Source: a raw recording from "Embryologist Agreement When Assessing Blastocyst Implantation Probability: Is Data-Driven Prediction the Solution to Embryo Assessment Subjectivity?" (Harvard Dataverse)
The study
The deposit holds 143 time-lapse recordings, each of one human IVF embryo. Its spreadsheets show that embryologists and a model graded the videos for implantation probability. There are no treatment or control groups; this embryo's grades and outcome are not given.

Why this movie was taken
It is one recording of many, collected for grading and not chosen for any event, so it may be uneventful. It shows one living embryo in a round microwell of a time-lapse incubator (EmbryoScope-type, inferred). Grey is label-free transmitted light at one focal plane; there is no fluorescent marker. The large ring is the wall of the well. 470 frames, about 15.1 min apart, run from 0.5 to 118.3 h on the instrument's clock (zero inferred to be insemination); frame 100 = 25.4 h, 200 = 50.5 h, 300 = 75.6 h, 400 = 100.8 h. No stimulus or treatment is recorded; insemination method and culture conditions are unknown. Pixel size is not recorded. The source is dim and compressed; it was shrunk to 360 px with fixed contrast, corner labels blanked, no registration. Later footage without an embryo in view was cut. Abrupt whole-field changes of position, focus or brightness are probably instrument or dish handling.

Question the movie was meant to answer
How does this embryo's appearance change over the recording, if at all, and when do any changes occur?

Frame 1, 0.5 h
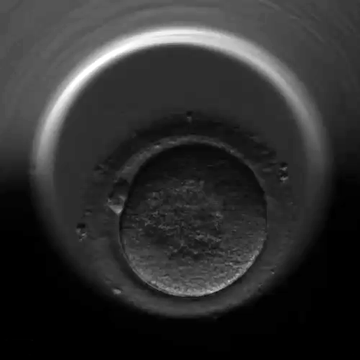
The system is a single human egg at the very start of development, a large cell stocked with maternal mRNA, proteins and mitochondria. It sits inside the zona pellucida, a glycoprotein coat that binds sperm and later holds the early blastomeres together. After sperm entry, calcium oscillations normally release the egg from metaphase II arrest. It then extrudes a second polar body and forms two pronuclei, which break down before first cleavage at roughly a day. The following divisions split the cytoplasm without growth while control passes to the embryonic genome, around the four- to eight-cell stage. Compaction and blastocyst formation normally follow by about day five, so this recording can test how far this embryo gets and when.

At present the egg is one undivided, rounded cell, with coarse granules gathered centrally, probably clustered organelles, and a smoother periphery. No pronuclei are visible, as expected this early, so fertilization cannot yet be confirmed. A small body lies in the perivitelline space beside the egg, probably the first polar body, which would mean meiosis I is complete. Only scattered specks, perhaps cumulus remnants, cling to the zona; such thorough stripping fits preparation for ICSI but does not prove it.

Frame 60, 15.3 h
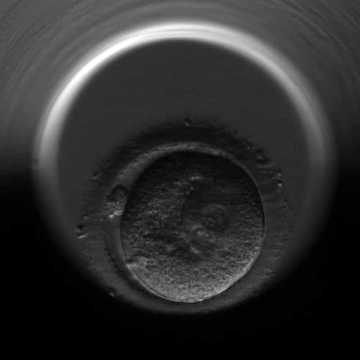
The egg has finished meiosis and become a probable zygote. At 2.8 h a second small body begins to bulge from the egg surface near the first, and by 3.0 h it stands clear, best read as the second polar body. It would carry away one set of maternal chromatids, a step driven by sperm-triggered calcium oscillations that switch off metaphase II arrest, although a parthenogenetically activated egg could do the same.

The first body stays in place while the newer one travels along the egg surface until about 8 h, then slows and shrinks from view after about 12 h. Because a new polar body is usually tethered to the cortex, the zygote may be rotating inside its zona, though the body could also be drifting.

Meanwhile the coarse central granules become finer and rearrange. A smoother region emerges by 10.8 to 11.8 h, round outlines appear within it at 13.8 h, and by 14.8 to 15.3 h they are two neighbouring discs holding small bodies, probably pronuclei with nucleolar precursors. They first become visible already close together, so any microtubule-driven migration that brought them together is not seen here. The cell remains undivided, consistent with DNA replication before first mitosis.

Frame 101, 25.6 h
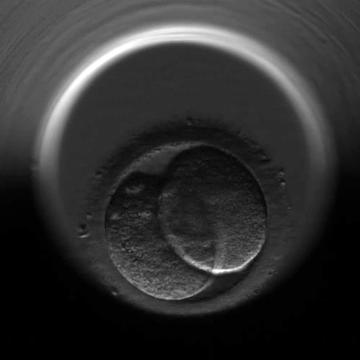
The zygote has completed its first mitosis and become a two-cell embryo. The two round outlines sharpen into pronuclei pressed together, distinct by 16.3 h. They contain small bodies, probably nucleolar precursors, that gather toward their interface by about 20 h. Two pronuclei, with the probable second polar body seen earlier, make normal fertilization more likely than parthenogenetic activation, though their parental origins cannot be read here.

Both pronuclei are still present at 22.9 h and lost at 23.1 h, while the cell is undivided and its cytoplasm becomes more uniform. CDK1–cyclin B activity has probably dismantled the nuclear envelopes, so that the parental chromosomes can join a spindle. Between 25.4 and 25.6 h an actomyosin ring has presumably split the egg into two broadly similar blastomeres, which overlap in this view. Envelope loss to cleavage thus took about 2.5 h, close to the mean of about 2.4 h in human embryos that formed transferable blastocysts (PMC4074839). No nuclei are clear in the daughters; the small round bodies over one could be polar bodies, vesicles or fragments.

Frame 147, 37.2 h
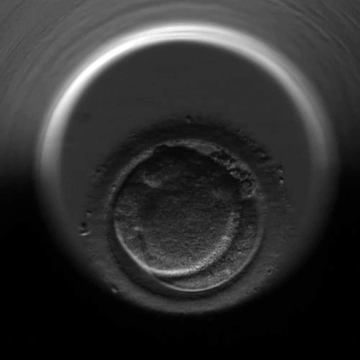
The embryo spends this interval in its second cell cycle, with its blastomeres rearranging early and then settling. The overlying blastomere slides across its sister until the two are almost stacked by 26.9 h, and continues until they lie more side by side at 27.6 h, with a cleft between them. By 29.4 h it again lies largely over the other, and this arrangement holds through 37.2 h. Such movement after first cleavage is common in human embryos and lasts about 4 h on average (PMC6521525). Cortical relaxation after cytokinesis and renewed adhesion inside the confining zona probably drive it, though passive rolling could contribute.

A blastomere edge ruffles at 26.4 to 26.9 h, a coarse, granular patch lies there by 27.1 h, and by 31.4 to 37.2 h it is a cluster of small bodies against the zona. These are probably cytoplasmic fragments shed from that unsettled cortex, perhaps with polar body remnants.

No further cleavage is evident, although the overlap could hide a cell. In other human embryos, a two-cell stage of roughly 10 to 12 h is usual, allowing DNA replication and preparation for mitosis. The overlying blastomere's cytoplasm looks more even at 37.2 h, but with no nuclei resolved, mitotic entry cannot be inferred.

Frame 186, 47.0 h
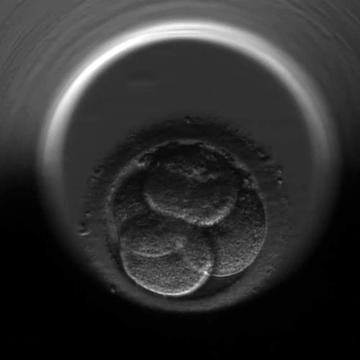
The embryo has completed its second round of cleavage and is now probably at the four-cell stage. The overlying blastomere divides first: it elongates and indents at 37.4 h, and by 37.7 h two daughters lie above their still undivided sister. That sister follows about 1.2 to 1.5 h later, when a new arc appears beneath the lower-left cell at 38.9 h and a separate rounded outline stands to its right by 39.4 h. The arc is probably the edge of a fourth, deeper cell, giving a roughly tetrahedral packing. The first blastomere's two-cell stage therefore lasted about 12 h, and the pair divided nearly in step; in other human embryos that made blastocysts, the gap averages 2.4 h (PMC4074839).

The upper blastomere's margin is ruffled from about 39.4 to 41 h and smooth by 42.4 h, as would be expected if the actomyosin cortex settles after cytokinesis. The fragment cluster is displaced along the zona as the cells divide, probably pushed by them.

From 42.4 to 47.0 h the arrangement barely changes, consistent with the third interphase and DNA replication. In other human embryos, the major genome activation begins around this stage to the eight-cell stage, but it cannot be seen here.

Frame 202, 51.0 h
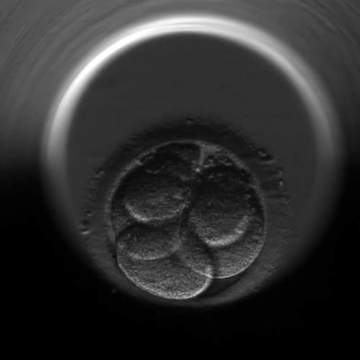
The embryo has begun its third round of cleavage, with one blastomere dividing ahead of the others. The arrangement stays nearly fixed from 47.0 to 49.0 h, then the upper blastomere becomes rounder by 49.5 to 50.2 h, as expected when a cell enters mitosis and its cortical actomyosin stiffens. It is still one outline at 50.7 h, and at 51.0 h two smaller outlines replace it, with a new cleft opening between them toward the zona. An actomyosin ring has presumably pinched the cell in two within a quarter of an hour; rearrangement alone would not readily explain the loss of one large outline and gain of two smaller ones.

The other blastomeres show no clear division, so the embryo likely has about five cells, though overlap leaves the count uncertain. This blastomere was probably born at the 37.7 h cleavage, so its cell cycle took about 13 h, within the range of other human embryos (14.4 ± 5.4 h from three to five cells, PMC4074839), where such asynchrony is common in this round. The lower-left blastomere looks flatter at 51.0 h, probably pressed by its neighbours as the daughters spread, and fragments near the zona are displaced.

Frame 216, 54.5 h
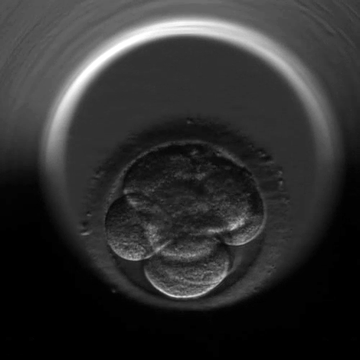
The embryo is continuing its third cleavage round, with its blastomeres changing neighbours as they divide. Little moves until about 52 h. Then the overlap between the two lower blastomeres widens and they shift across one another through 53.2 h, while fragments shift in the cleft between the upper cells.

The packing changes fastest between 53.2 and 53.7 h. At 53.5 h a large cell fills the centre and bottom of the embryo; by 53.7 h a smaller rounded cell lies below and a separate, newly edged cell lies above it. That is probably a cleavage, although one cell sliding over another could look similar. By 54.5 h, separate rounded cells bulge from the left and right flanks and the lower side of an upper mass of overlapping cells, and space has opened under the zona. Rounding and pinching by cortical actomyosin, plus weak cell adhesion, probably drive this.

Some outlines look smaller than at 51.0 h, so six to eight cells is plausible. An arc inside the lower cell suggests that another lies stacked with it. The blurred upper boundaries probably reflect overlap rather than compaction, since the peripheral cells remain distinctly rounded. In other human embryos, eight cells are reached at a mean of about 62 h, with wide spread (PMC4074839).

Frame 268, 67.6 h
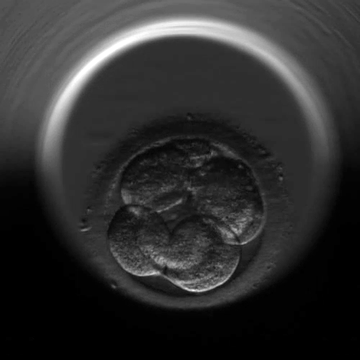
The embryo has probably entered a long interphase of its fourth cell cycle, with blastomeres settling and enlarging their contacts rather than dividing. The blurred upper mass resolves by 56.8 h into left and right cell outlines, with fragments between them at the zona, which supports the earlier reading of overlap rather than compaction. The two lower blastomeres come together over the same period. From 56.8 to 63.3 h the packing then barely changes, and no further cleavage is evident. Six to eight cells remains plausible, because deeper cells show only as arcs.

Between 63.3 and 67.6 h the lower cells shift slightly, and their outer margins taper into a shallower cleft where they meet. Increasing E-cadherin adhesion and actomyosin tension could begin to flatten them this way, but rolling could too. Most outlines stay rounded, so compaction is not established. The small central gap is probably intercellular space, not a blastocoel. In other human embryos, a pause near eight cells is common while embryonic transcription takes over.

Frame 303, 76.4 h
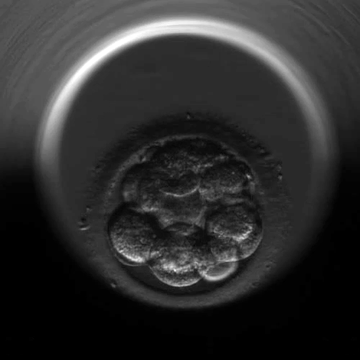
The embryo has left its long interphase and is going through another asynchronous cleavage round, probably the fourth, without growing overall. Little changes until 69.6 h. At 69.8 h the large upper-right blastomere is replaced by two smaller outlines, the lower one distinctly round. The upper-left cell follows within an hour, splitting between 70.6 and 70.8 h. After a pause the lower half takes its turn: the broad lowest cell gives way to two unequal outlines between 73.8 and 74.1 h, and the tall lower-left cell becomes a rounder cell with another edge behind it by 74.6 to 74.8 h. Each visible split takes about 15 min, while the round as a whole spreads over some 5 h. The arrangement then changes much less through 76.4 h.

Roughly ten to twelve outlines are now visible, a minimum because deeper cells are hidden. The small, smooth body bulging beside the lower cells appears in the same step as the lowest cell splits, so a small daughter blastomere is likely, though a fragment or bleb is possible.

The lower margins are clearly rounded again, so the shallower cleft at 67.6 h was not lasting compaction. Mitotic rounding probably loosened those contacts. The smooth central outline is probably a deeper cell or an intercellular gap; cavity formation is not evident.

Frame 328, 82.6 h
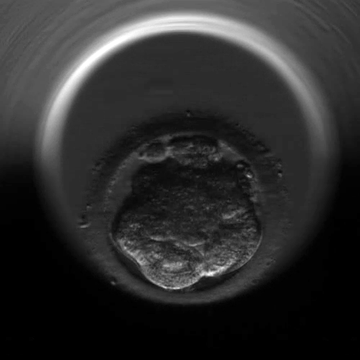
The embryo is now compacting into a morula, this time with convincing evidence. At 77.4 to 78.4 h the blastomeres are still individually rounded. By 79.4 to 80.6 h the smooth central region has largely closed and the upper boundaries are fading; by 82.6 h most cells form one mass with shallow outer clefts. In human embryos, actomyosin tension at the outer cell surfaces drives compaction, with E-cadherin holding the cells together; that is probably the mechanism here. Closer packing prepares for polarity, sealing and the later separation of inner and outer cells.

The mass pulls away from the upper zona, leaving space there. A small rounded body, apparent by 79.4 h, and a granular clump, distinct by 81.6 h, stay outside, probably excluded cells or fragments. The lower lobe still bulges, so compaction looks incomplete. The smooth body beside it is no longer distinct, having been absorbed, covered or moved out of focus. No cavity is evident, and the cell count is now unreadable.

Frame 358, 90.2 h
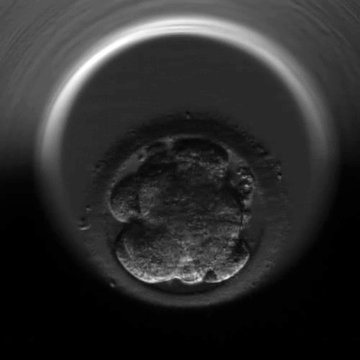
The morula first tightens, then partly loosens as its outer cells probably enter another, asynchronous cleavage round. From 82.6 to 85.1 h the lower lobe is drawn into the mass and most of its outer margin becomes smooth, apart from a notch on the right flank that is deepest near 84.6 h. Compaction peaks at 85.1 to 85.4 h and then begins to reverse.

From 85.6 h a rounded cell bulges from the lower side. It remains a single dome for about an hour and at 86.9 h is cleft into two unequal rounded outlines. One outline becoming two in place makes division the best reading, though a second cell surfacing cannot be excluded. Both flatten into broader lobes by 88.7 h, as daughters would when they readhere. A left-flank cell bulges from about 86.4 h, two outlines lie there by 89.2 to 89.7 h, and by 90.2 h one stands out behind a deep cleft. Mitotic rounding probably weakens contacts for a short time; failing adhesion is an alternative.

The granular, vesicle-like cluster beside the right zona remains outside the mass, probably fragments. The pale patches at 87.2 to 88.9 h do not persist as a cavity, so blastocoel formation is not evident.

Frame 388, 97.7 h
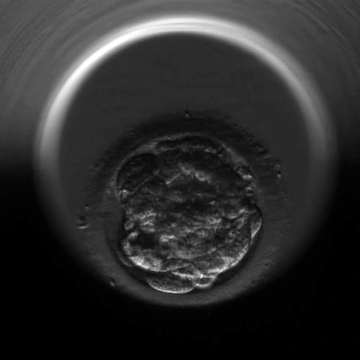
The morula mostly compacts again, then probably begins forming fluid spaces, though no stable blastocoel is established yet. Between 90.2 and 92.7 h the deep left-flank cleft becomes shallow and the lower clefts smooth out. This recovery is what brief mitotic rounding would predict. It is incomplete, however: one granular cell high on the left flank keeps its own outline through 97.7 h, so weaker adhesion of some outer cells remains possible.

From 93.9 h the interior becomes patchy, and by 95.2 h fine cell borders cross it. From 95.9 to 96.2 h a sharp-edged compartment opens within the lower-left region, is clearest at 96.4 to 97.0 h, and by 97.2 to 97.7 h has shrunk or closed. In mouse embryos, fluid parts the cell contacts into many tiny lumens that exchange fluid and coarsen into one cavity (PMC8445475). That probably applies here, although a vacuole or a repositioned cell could look similar.

A smooth body protrudes from the left flank at 95.2 h only, absent 15 min before and after. Growth and withdrawal that fast suit a bleb, or fluid leaking through an unsealed junction. A right-flank bulge persists, and flattened lobes lie along the lower margin at 97.7 h, so the outer layer is still uneven.

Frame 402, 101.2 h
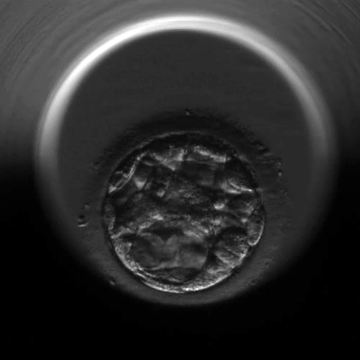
The embryo is now becoming an early blastocyst, as fluid probably collects in cavities that persist and push the outer cells outward. A smooth patch reappears in the lower-left region at 98.2 to 99.0 h, becomes a sharply bounded round compartment by 99.5 h, and enlarges and broadens through 101.2 h. It lies where the transient space was seen at 96.4 h, which supports that space having been an early fluid pocket. By 100.7 h, smooth, angular spaces also separate cells in the upper region, so several pockets may coexist.

The left flank swells and the lower lobes flatten, until by 101.2 h the nearly round embryo fills most of its zona. This overall expansion favours fluid uptake over isolated vacuoles. In mouse embryos, Na⁺/K⁺-ATPase creates the osmotic gradient that draws in water, and tight junctions retain it. The thin, curved lower rim is probably stretched, early trophectoderm; an inner cell mass cannot yet be identified.

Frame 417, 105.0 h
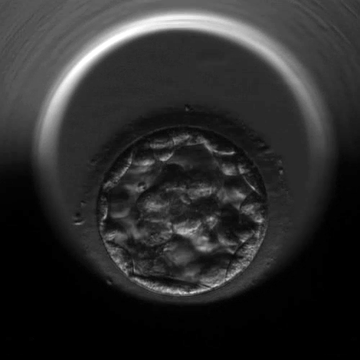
The early blastocyst expands, contracts suddenly, then refills beyond its earlier size. The lower-left compartment is sharply bounded at 102.0 h and the embryo fills the zona at 102.5 h. By 102.7 h, one 15-min interval later, the outer layer has pulled back on the right flank, exposing the excluded vesicle-like cluster, and by 103.0 to 103.2 h most clear spaces have faded. The outlined area falls by about a fifth, perhaps a quarter to a third of the volume. Embryologists call losses under half a contraction rather than a collapse (PMC6993169). Fluid leaking through immature junctions, actomyosin contraction, or cells rounding for mitosis in the outer layer could cause it; so abrupt an onset fits a leak or contraction better than gradual rounding.

Recovery is slower but still quick: the gap narrows from 103.0 h, largely closes by 103.7 h, and clear spaces widen beneath the outer cells through 105.0 h. Continued ion-driven water uptake and resealed junctions would explain this. The embryo now presses against the zona, and specks attached outside have moved outward, so internal pressure is probably stretching the coat.

Flattened, scalloped cells line much of the periphery, probably trophectoderm. Clear space partly surrounds a central granular clump, which could include inner cell mass, but trophectoderm above or below this plane could look similar.

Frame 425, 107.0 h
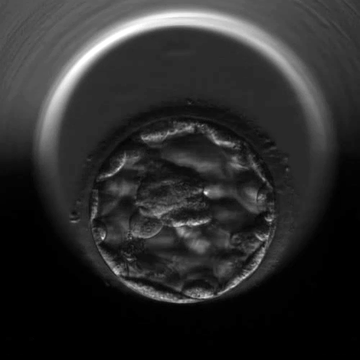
The blastocyst keeps expanding, with no further collapse, as it accumulates fluid and its inner cells draw into a more discrete mass. Between 105.0 and 107.0 h its diameter grows by roughly 8 to 9%, about a quarter more volume if it is near-spherical, and specks on the zona again move outward. This rise probably means the outer layer's junctions now retain pumped water better than during the earlier collapse.

Clear spaces widen and probably merge, especially to the right of the central clump, whose border sharpens by 106.7 h. That strengthens the case for an inner cell mass, although trophectoderm seen face-on remains possible. A rounded cell becomes distinct at the clump's lower-left edge from 106.0 h, perhaps exposed by retreating contacts or rounding for mitosis.

Trophectoderm thins along parts of the rim, while a dome-shaped cell stands out at the bottom by 106.7 h; it may be rounding to divide, but no division is seen. A dark granular cluster below the rounded cell could be fragments or a dying cell.

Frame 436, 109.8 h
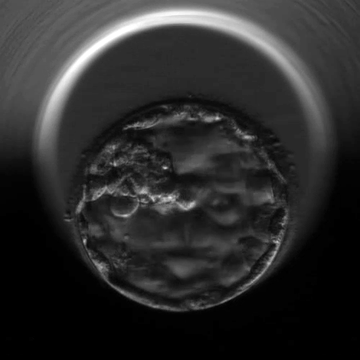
The blastocyst is now expanding strongly, and its fluid spaces behave as one dominant cavity that leaves the presumptive inner cell mass to one side. Diameter rises steadily by about 14% over 2.8 h with no collapse, nearly half again the volume if it is near-spherical. Sustained ion-driven water uptake behind tight junctions probably powers this. The trophectoderm moves outward faster than specks on the zona's outer face, so the zona is thinning as it stretches; it remains unbreached in this plane.

The central clump becomes compact by 108.0 h and shifts to the upper-left wall, where it keeps a broad attachment. This off-centre position strengthens its identity as inner cell mass over face-on trophectoderm. A thin strand runs from it toward the trophectoderm of the opposite lower wall from 107.8 h, is thickest at 108.3 to 108.8 h and fades by 109.8 h. This is best read as a cytoplasmic string, a thin link between inner cell mass and mural trophectoderm seen in about 80% of blastocysts in one human series (PMC10366360). It could begin as a cell contact drawn out while the cavity widens.

The rounded cell stays attached without dividing, looking smoother and slightly smaller. The dome-shaped rim cell flattens, which favours stretching over mitosis.

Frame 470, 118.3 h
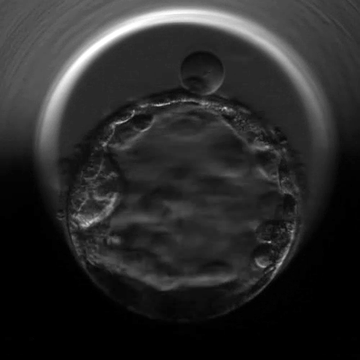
The blastocyst expands to a peak, then contracts slightly as it probably begins to hatch. Its diameter grows by about 15 to 17% between 109.8 and 115.0 to 115.5 h, then falls by roughly 5% by 118.3 h. A blurred projection appears outside the upper zona from 111.8 h, beside an old surface speck, swells into a larger attached body by 114.0 h, and is a sphere by 114.8 h. It is probably a trophectoderm bleb or fluid-filled vesicle squeezed through a narrow zona opening by cavity pressure. Whether that opening arose naturally, from ICSI or from assisted hatching is unknown, and the neck is not resolved.

A second rounded cell appears beside the first under the presumptive inner cell mass at 110.0 to 110.5 h, perhaps its daughter or a neighbour, and both sink into the mass by 111.3 h. A thin string again spans the cavity toward the opposite wall from 111.0 to 113.0 h. Small beads lie along this path; one moves from the trophectoderm side toward the inner cell mass between 112.8 and 114.3 h, as vesicles do along cytoplasmic strings in other human blastocysts (PMC10366360).

The inner cell mass blurs, probably leaving focus, then by 118.3 h is a sharply bounded cap spread along the left wall, while rounded cells stand out on the lower-right wall. A dark band between the lower trophectoderm and outer margin widens from about 111 h, already during expansion, so shrinkage alone does not explain it; a tilted or out-of-focus wall could. Fluid escape or actomyosin contraction could cause the late shrinkage. Most of the embryo remains inside the zona, so hatching is incomplete.

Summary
A human embryo divides its maternal cytoplasm without growth, then builds a sealed epithelium that pumps fluid around an inner cell group. Here the egg probably extruded its second polar body at 2.8 to 3.0 h and showed two apposed pronuclei from about 14 to 15 h. These vanished at 23.1 h, and two cells were present at 25.6 h. One blastomere divided by 37.7 h and its sister probably at about 39 h, giving four cells; asynchronous cleavages followed from 51.0 h and again from 69.8 h. The blastomeres compacted from about 79 h, loosened from 85.6 to 90 h, probably for mitosis, and had largely recompacted by 92.7 h, though one outer cell stayed distinct. Tension and E-cadherin adhesion probably drive this, as known elsewhere.

Fluid spaces became persistent from about 98 to 101 h. After an abrupt, partial contraction at 102.7 h, the blastocyst expanded, thinned its zona and by 109.8 h had one dominant cavity with an off-centre, presumptive inner cell mass, linked for a time to the opposite wall by thin strings. A vesicle emerged outside the zona from 111.8 h, expansion peaked around 115 h, and slight shrinkage followed. Ion pumping, junction sealing and gene activation are inferred from other work.

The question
The embryo's appearance changes profoundly, from one undivided cell to an expanded blastocyst, and the movie answers this clearly for the main stages. The frames at 0.5, 47.0, 76.4, 101.2 and 118.3 h show the egg, probable four-cell stage, later cleavage, early cavitation and expanded blastocyst. Pronuclear loss (23.1 h), first cleavage (25.6 h), second cleavages (37.7 h and about 39 h), compaction (79.4 to 85.4 h) and contraction (102.7 h) come from intermediate frames.

The answer is partial for finer events: overlap in one plane hides exact cell counts after four cells, polar body fate, inner cell mass identity and the neck of the vesicle. Hatching is incomplete, and implantation cannot be inferred.

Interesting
1. A smooth sphere sits outside the upper zona at 118.3 h while most of the embryo remains inside. It could be trophectoderm herniating through a small hole, or an anucleate bleb. I am fairly confident it came from the embryo, because it swelled from a small projection over about 3 h, but unsure of its content. Focal stacks, DNA and membrane dyes, and ICSI or assisted-hatching records would test this.

2. Compaction reverses from 85.6 to 90.2 h, then largely recovers. One bulging cell becomes two within about 1.3 h, so mitotic rounding is the likely cause, with moderate confidence; weak adhesion may contribute, since one outer cell stays distinct. Live chromatin and membrane imaging would show whether loosening cells are in mitosis.

3. A clear pocket appears at about 96 to 97 h, closes, and returns in the same region at 98.2 to 99.0 h; the early blastocyst then loses about a fifth of its outlined area within 15 min at 102.7 h and refills within about an hour. Sealing may be immature and the site predisposed to collect fluid; confidence is low to moderate. Dextran tracers, junction imaging and Na⁺/K⁺-ATPase or myosin inhibition in research-donated embryos could separate leakage from contraction.

4. Thin strings cross the cavity at 107.8 to 109.5 h and 111.0 to 113.0 h, and a bead moves toward the inner cell mass at 112.8 to 114.3 h. These are probably cytoplasmic strings carrying vesicles (PMC10366360), with moderate confidence; drifting debris is the alternative. Faster imaging in several planes with a membrane dye would show whether cargo is transported.

